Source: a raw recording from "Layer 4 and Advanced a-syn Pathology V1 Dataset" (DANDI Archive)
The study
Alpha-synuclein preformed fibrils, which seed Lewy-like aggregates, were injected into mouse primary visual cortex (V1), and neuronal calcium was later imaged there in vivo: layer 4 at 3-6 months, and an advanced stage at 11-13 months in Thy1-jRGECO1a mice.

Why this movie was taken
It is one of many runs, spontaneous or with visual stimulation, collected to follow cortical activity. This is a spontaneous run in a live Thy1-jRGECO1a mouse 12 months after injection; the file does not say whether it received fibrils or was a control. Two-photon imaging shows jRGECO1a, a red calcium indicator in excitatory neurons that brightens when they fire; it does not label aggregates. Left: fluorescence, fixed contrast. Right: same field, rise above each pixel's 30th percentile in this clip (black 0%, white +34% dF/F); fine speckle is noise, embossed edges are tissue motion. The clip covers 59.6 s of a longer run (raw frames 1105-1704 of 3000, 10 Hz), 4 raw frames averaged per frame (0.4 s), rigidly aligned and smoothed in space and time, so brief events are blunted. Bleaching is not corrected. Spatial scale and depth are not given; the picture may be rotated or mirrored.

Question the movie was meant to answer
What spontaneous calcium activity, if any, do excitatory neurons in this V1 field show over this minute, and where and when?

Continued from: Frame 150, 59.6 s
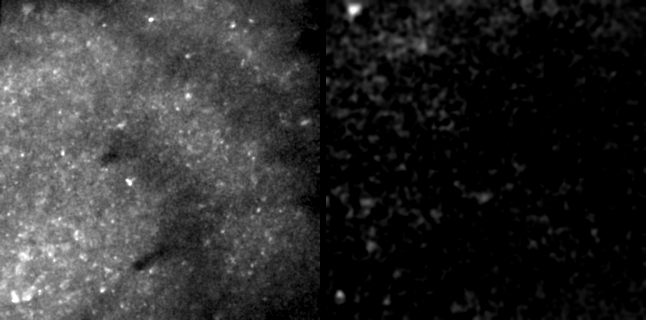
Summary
Excitatory neurons in V1 drive one another through recurrent synapses and long-range inputs. Spikes admit calcium, which jRGECO1a reports; compact sites are probably cell bodies or thick processes, and the haze is summed neuropil. In this mouse, quieter periods alternated with loosely shared rises, seen around 1-2.4, 7.2, 12.8, 16, 19.2, 23.2, 27, 34, 36.4, 39.6, 46, 48, 50 and 57 s. The largest, at 7.2 s, lifted mean fluorescence about 13% above baseline and the next, at 34 s, about 8%; those at 36.4, 39.6 and 57 s reached only about 2%. Neuropil lifted over much of the field while a few scattered sites fired, often in sequence, and most faded within one to two seconds. Between rises, single sites fired almost alone, as at 10.8, 18.0, 42.8 and 48.8 s. Several places fired repeatedly: one border site burst strongly at 9-12, 22.4-24, 26-27.6 and 39-40 s, with weaker events between. The deepest lows came near 25, 38, 42-44, 48.8 and 54 s. Fluctuating internal drive or brain state probably recruits the network, while individual neurons also fire independently. Focus shifts may alter some field-wide changes, and bleaching may deepen the later lows.

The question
The movie answers this partly. It shows spontaneous activity throughout the minute: sparse, local transients beside and across the vessel-like gaps, in the brighter tissue and near the field borders, many of them returning to the same places. The best evidence is the border site, whose filled raw spot brightens by about 45-55% and decays in each of its four strong bursts; at 9-11 s it does so while neuropil sinks to a low. The isolated sites at 18.0 and 48.8-49.2 s are also good evidence, because each rises and decays where activity had occurred before. The site at 59.6 s has a raw spot, but the clip ends before it can decay. Less certain are the true extent of field-wide rises, exact onset times and which sites are whole neurons, given focus changes, smoothing and unclear cell outlines. Nothing here can be attributed to alpha-synuclein.

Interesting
1. Local leaders: single sites peaked before the neuropil did and were fading as it rose, near 5.6, 26.4, 33.2 and 49.2 s. The process at 56.8 s instead peaked with the neuropil. Leaders could help ignite shared activity or simply receive drive early. The order is moderately certain, causation is not. Test lead times across the full run, then stimulate such cells optogenetically.

2. Recurring drive: shared rises returned every 2-7 s or so, sometimes favouring one region. This could reflect arousal, movement or fluctuating cortical state. Recurrence is fairly certain, its neural origin only moderately: the regional bias tends to follow one image axis, and recordings of this and another mouse show similar gradients, so motion or focus tilt could contribute. Record pupil, running and local field potential, with a calcium-insensitive reference fluorophore.

3. Stable puncta: several very bright puncta, including a cluster near the upper gap that varies by only about 6%, persist from 0.0 to 59.6 s without strong transients. Thy1-jRGECO1a lines accumulate the indicator in lysosomes [PMC6181368], so that is a likely identity, with age-related lipofuscin another. Persistence is clear, identity is a guess. Test with spectral or lifetime imaging and histology, comparing indicator-negative mice of the same age.

